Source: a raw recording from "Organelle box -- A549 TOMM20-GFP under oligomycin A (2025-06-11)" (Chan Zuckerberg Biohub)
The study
Live A549 human lung adenocarcinoma cells, GFP-tagged at endogenous TOMM20 (mitochondrial outer membrane), were given oligomycin A (0.5 or 5 µM), which blocks mitochondrial ATP synthase, or the vehicle DMSO, and imaged on a spinning-disk confocal from about 3 h or about 21 h after treatment.

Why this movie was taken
It is one of nine fields of well 04, an uninfected DMSO control for the wells given oligomycin 3 h before imaging. Fields of one well may overlap and are not independent replicates. Top left: TOMM20-GFP. Top right: brightfield, one plane. Bottom left: nuclear stain. Bottom right: merge, GFP green, nuclear stain magenta. There are 3 frames, at 3, 4 and 5 h after DMSO; cells can move, divide or detach unseen between them. Scale 0.349 µm per pixel. GFP is a maximum projection that may not span the cells' whole depth. Contrast is fixed, with gamma 0.7; the brightest parts can saturate. Bleaching, drift and focus are uncorrected. The recording was not chosen for what it shows and may be uneventful.

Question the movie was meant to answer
In vehicle-treated cells, what do the mitochondria, nuclei and cell outlines look like, and does anything change between 3 and 5 h?

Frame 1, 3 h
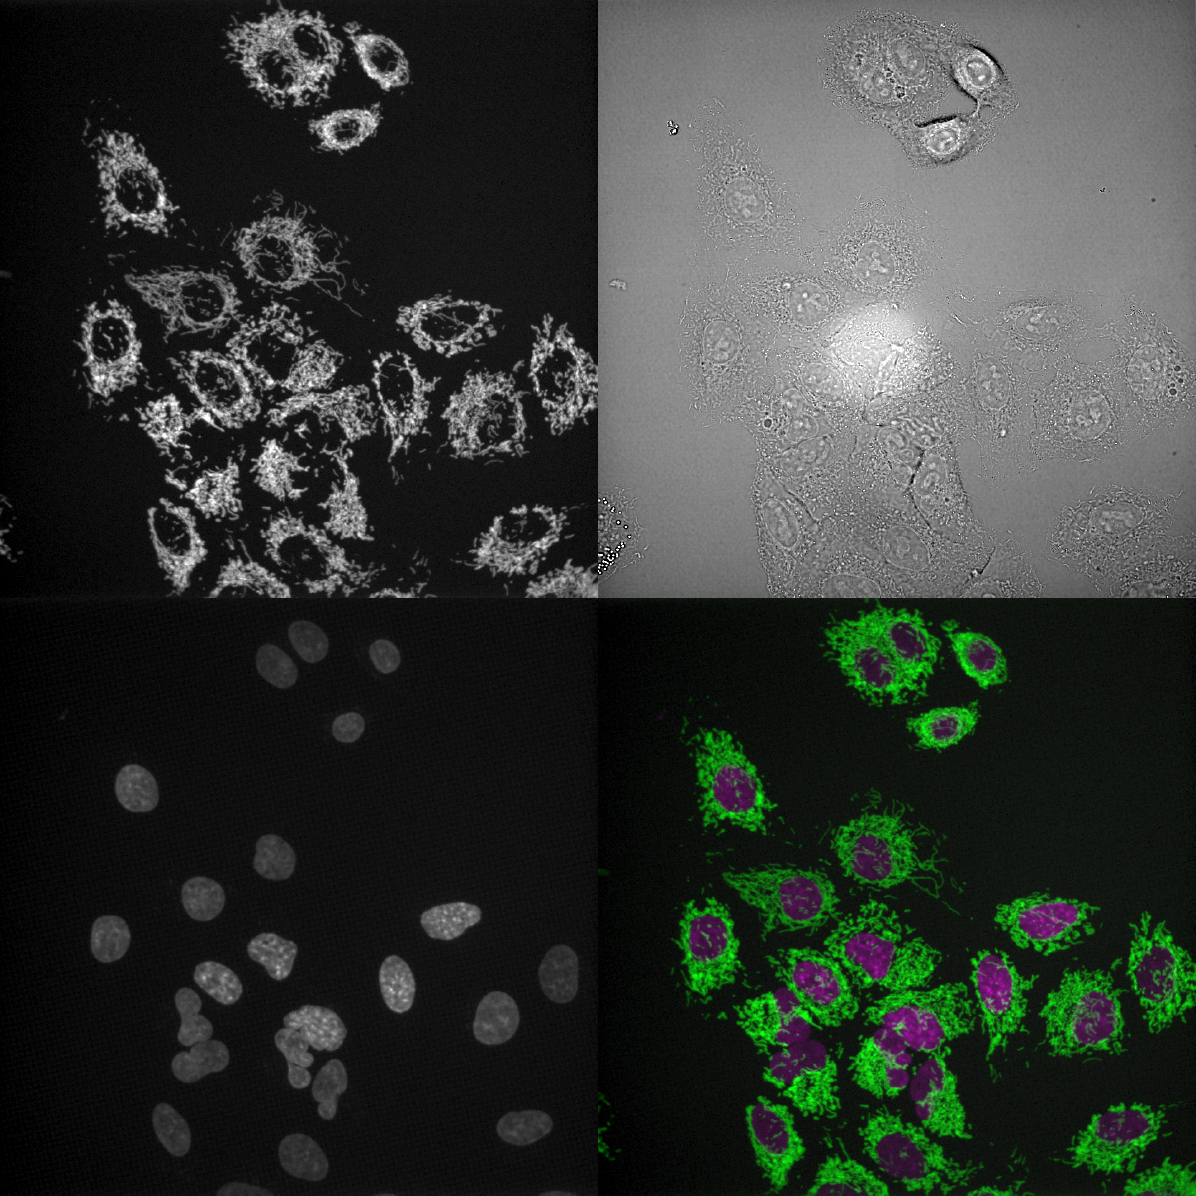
These are A549 lung carcinoma cells, whose mitochondria are constantly remodelled by fusion, fission and transport along microtubules. TOMM20 is a receptor of the protein-import complex in the outer membrane, so its GFP tag outlines mitochondrial shape and distribution but does not report membrane potential or ATP output. Inside, respiration pumps protons that drive ATP synthase. Oligomycin blocks that enzyme, and in other cells this can lead to mitochondrial fragmentation. These cells received only DMSO, so they give the baseline for that comparison.

At 3 h most cells are flat and well spread, with mitochondria densest around the nucleus and sparser toward the edge. Many cells hold mixed short rods and tubules, while two neighbours carry longer filaments, one sending them well out into its periphery; untreated cells thus already vary. Filaments lying across nuclei are probably above or below them, merged by the projection.

Two small, thicker cells with compact mitochondria and small nuclei remain joined by a thin strand, probably daughters of a recent division. Their larger neighbour appears binucleate. In the crowded cluster several nuclei are lobed or overlapping, and some show bright chromatin foci. No mitotic chromosomes are evident, and one vesicle-filled cell at the edge may be stressed.

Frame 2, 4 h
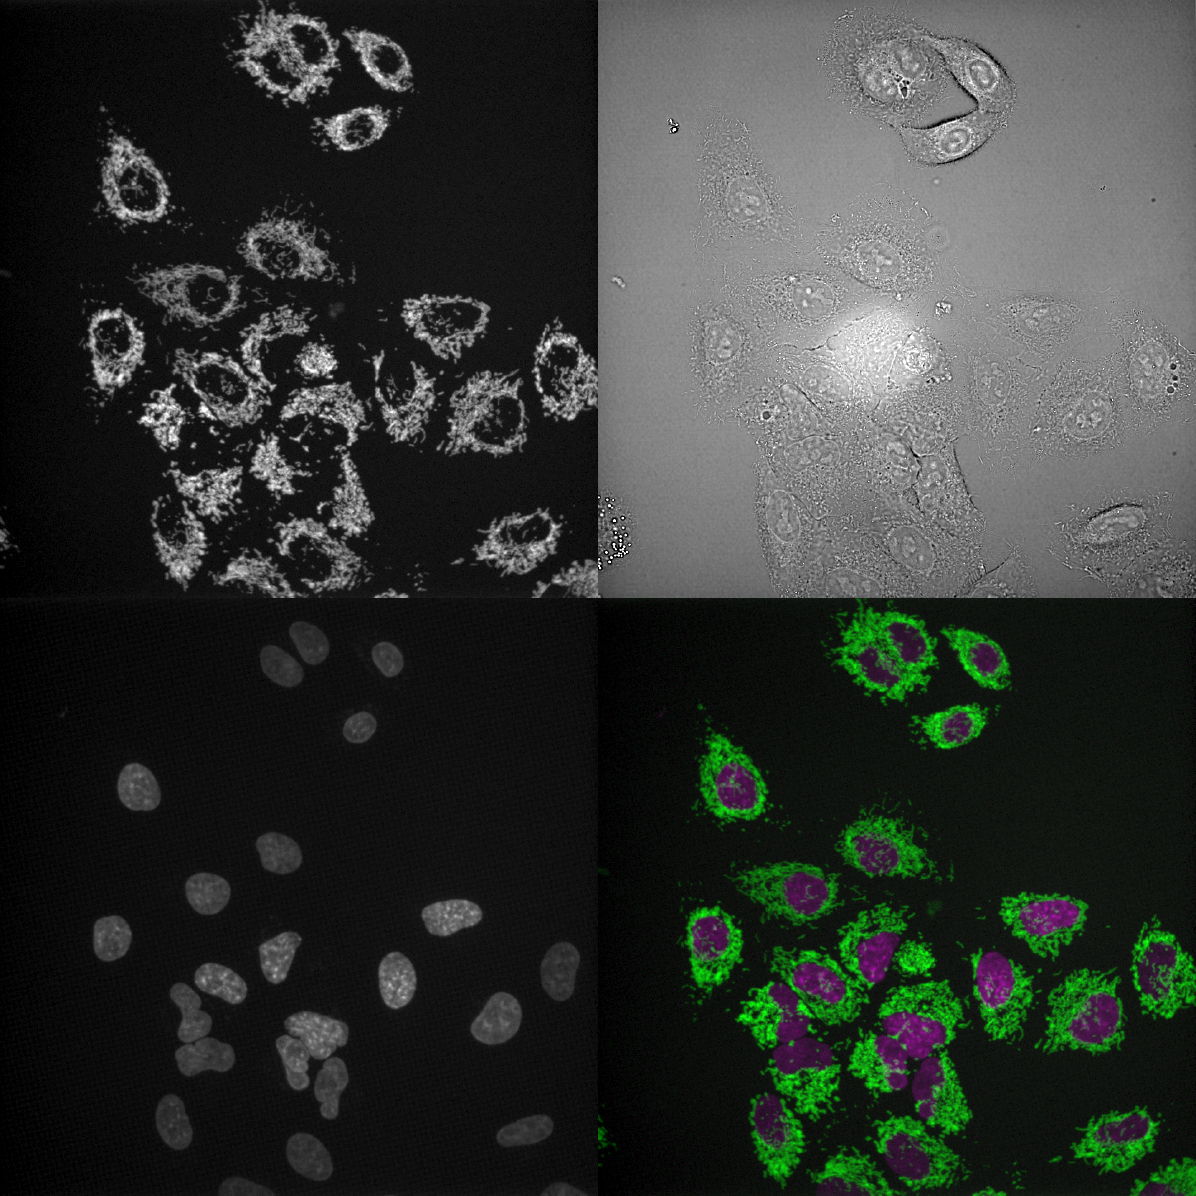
Over this hour the vehicle-treated cells draw their mitochondria inward: the area the organelles occupy falls by about a tenth, and it falls in every well-separated cell, while most keep their mix of rods and tubules. Net transport toward the nucleus could do this, though thin peripheral mitochondria leaving the imaged depth could add to it. The cell that sent long filaments into its periphery has lost most of them, but brightfield still shows its thin margin, so fission or inward transport explains this better than retraction of the cell edge. Its neighbour stays filamentous, so clear shortening is not yet population-wide.

The sharpest local change is in the cluster: a mitochondrial patch beside one nucleus has become a compact island of roughly 120 µm², while that nucleus has narrowed and its remaining mitochondria form an arc on the opposite side. No stained nucleus lies under the island. Brightfield shows a thickened body there with blebs along its free edge and a boundary line facing the nucleus, so it is probably a contracting cytoplasmic lobe or a detached fragment; whether a bridge remains is unresolved.

The two small cells have flattened and now touch along a broader contact, supporting respreading after division. The lower-right cell instead thickens around a slimmer nucleus while its thin margin stays spread, suggesting contraction of the cell body rather than of its edge. No mitosis is visible.

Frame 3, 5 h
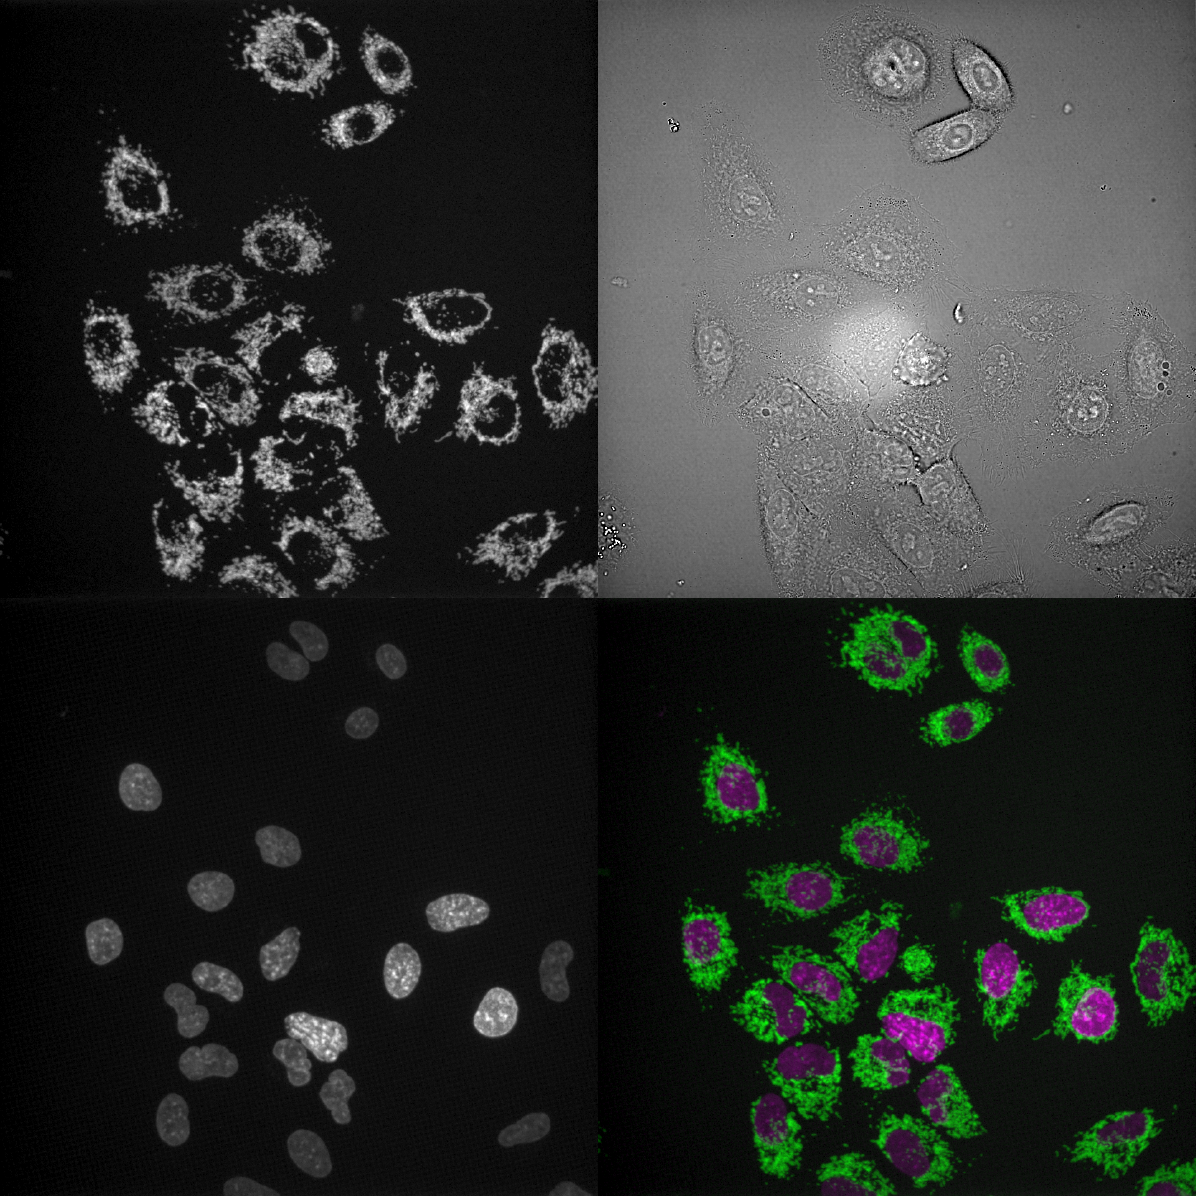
Mitochondria keep withdrawing toward the nucleus over this hour, losing about another tenth of the area they cover although these cells received only vehicle. The neighbour that stayed filamentous at 4 h now holds mostly short rods and dots, so fission has probably outpaced fusion there; across the field shortening is less certain than inward movement, and focus could exaggerate both. Imaging light or dye stress is a possible cause. Mitochondrial changes in oligomycin wells must be judged against this drift.

Most nuclei also stain more strongly, by about a quarter in the typical cell, after an hour with almost no change. One right-hand nucleus brightens almost threefold while its area shrinks by about 12%, and its mitochondria close in around it inside a margin that stays spread. So large a gain points mainly to more dye entering or staying in the nucleus, with compaction at most a contributor. Its nucleoli remain visible, so mitosis is not established.

The mitochondrial island persists and tightens slightly; the body around it is now rounded and blebbed on all sides, still without a nucleus, which supports a cytoplasmic lobe or fragment. Any attachment remains unresolved. Lower in the cluster, gaps open between cells that had lain edge to edge. The binucleate cell thickens into a dome around its nuclei, which move together, while its thin margin stays spread; it has lost contact with the two small cells, which still touch each other.

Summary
A549 mitochondria balance fusion, fission and microtubule transport. TOMM20-GFP outlines their outer membrane, so it shows shape and position, not respiration. At 3 h most vehicle-treated cells were well spread, with mixed rods and tubules concentrated around the nucleus; two neighbours carried long filaments. Mitochondria then drew inward in both hours, and the area they covered had fallen by about a fifth by 5 h, while several cells kept their thin margins spread. One filamentous cell had lost most of its long filaments by 4 h and the other by 5 h, suggesting fission outpaced fusion there, although focus may contribute. In the cluster a mitochondrial patch had become a nucleus-free island in a partly blebbed body by 4 h, which was rounded and blebbed all round by 5 h. Two small cells, probably recent daughters, spread and broadened their contact. The binucleate cell and the lower-right cell thickened around their nuclei. Between 4 and 5 h most nuclei stained more strongly, one right-hand nucleus almost threefold as it shrank slightly. Neither mitotic chromosomes nor clear apoptotic nuclear fragmentation was evident.

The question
Partly answered. The 3 h frame shows the baseline well: perinuclear networks of rods and tubules, mostly oval nuclei with some lobed or overlapping ones, and flat cells with thin edges. Comparing 3, 4 and 5 h shows that vehicle cells do change: mitochondria withdraw steadily, some cells lose long filaments, a few cell bodies thicken, and most nuclei brighten by 5 h. Two other fields of this well and a field recorded from 21 h after DMSO show the same inward drift and late nuclear brightening, so these changes probably follow the imaging session rather than the time since DMSO. Imaging light, dye and focus are still not separated, there is no untreated or unilluminated comparison, and fields of one well are not independent. Brightfield glare obscures part of the cluster.

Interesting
First, mitochondria withdrew in vehicle cells, and a few cells lost their long filaments. I am fairly sure of the smaller area, less sure how far mitochondria shortened across the field, and unsure of the cause. Stress-induced fission by DRP1, inward transport or loss of thin edges from the imaged depth are possible. Test by varying light dose and dye separately, with full-depth stacks and DRP1 inhibition.

Second, the island of mitochondria without a nucleus sat in a blebbing body that rounded up. It could be a shed cytoplast or a contracting lobe still attached to its cell. The absence of a stained nucleus is clear; detachment is not. Minute-scale imaging with a membrane dye, plus photobleaching a cytosolic marker to test continuity, would decide.

Third, one right-hand nucleus brightened almost threefold between 4 and 5 h while losing only about 12% of its area, an extreme case of a gain shared by most nuclei. Its summed stain more than doubled, which compaction alone would hardly produce, so altered dye uptake or efflux is the leading guess; if the stain is Hoechst, A549 cells are known to vary in its export by ABCG2 (PMC5113006). Stress compaction or early mitotic entry could add to it. A histone-tagged fluorophore, phospho-histone H3 and caspase staining, and blocking dye efflux would separate these.

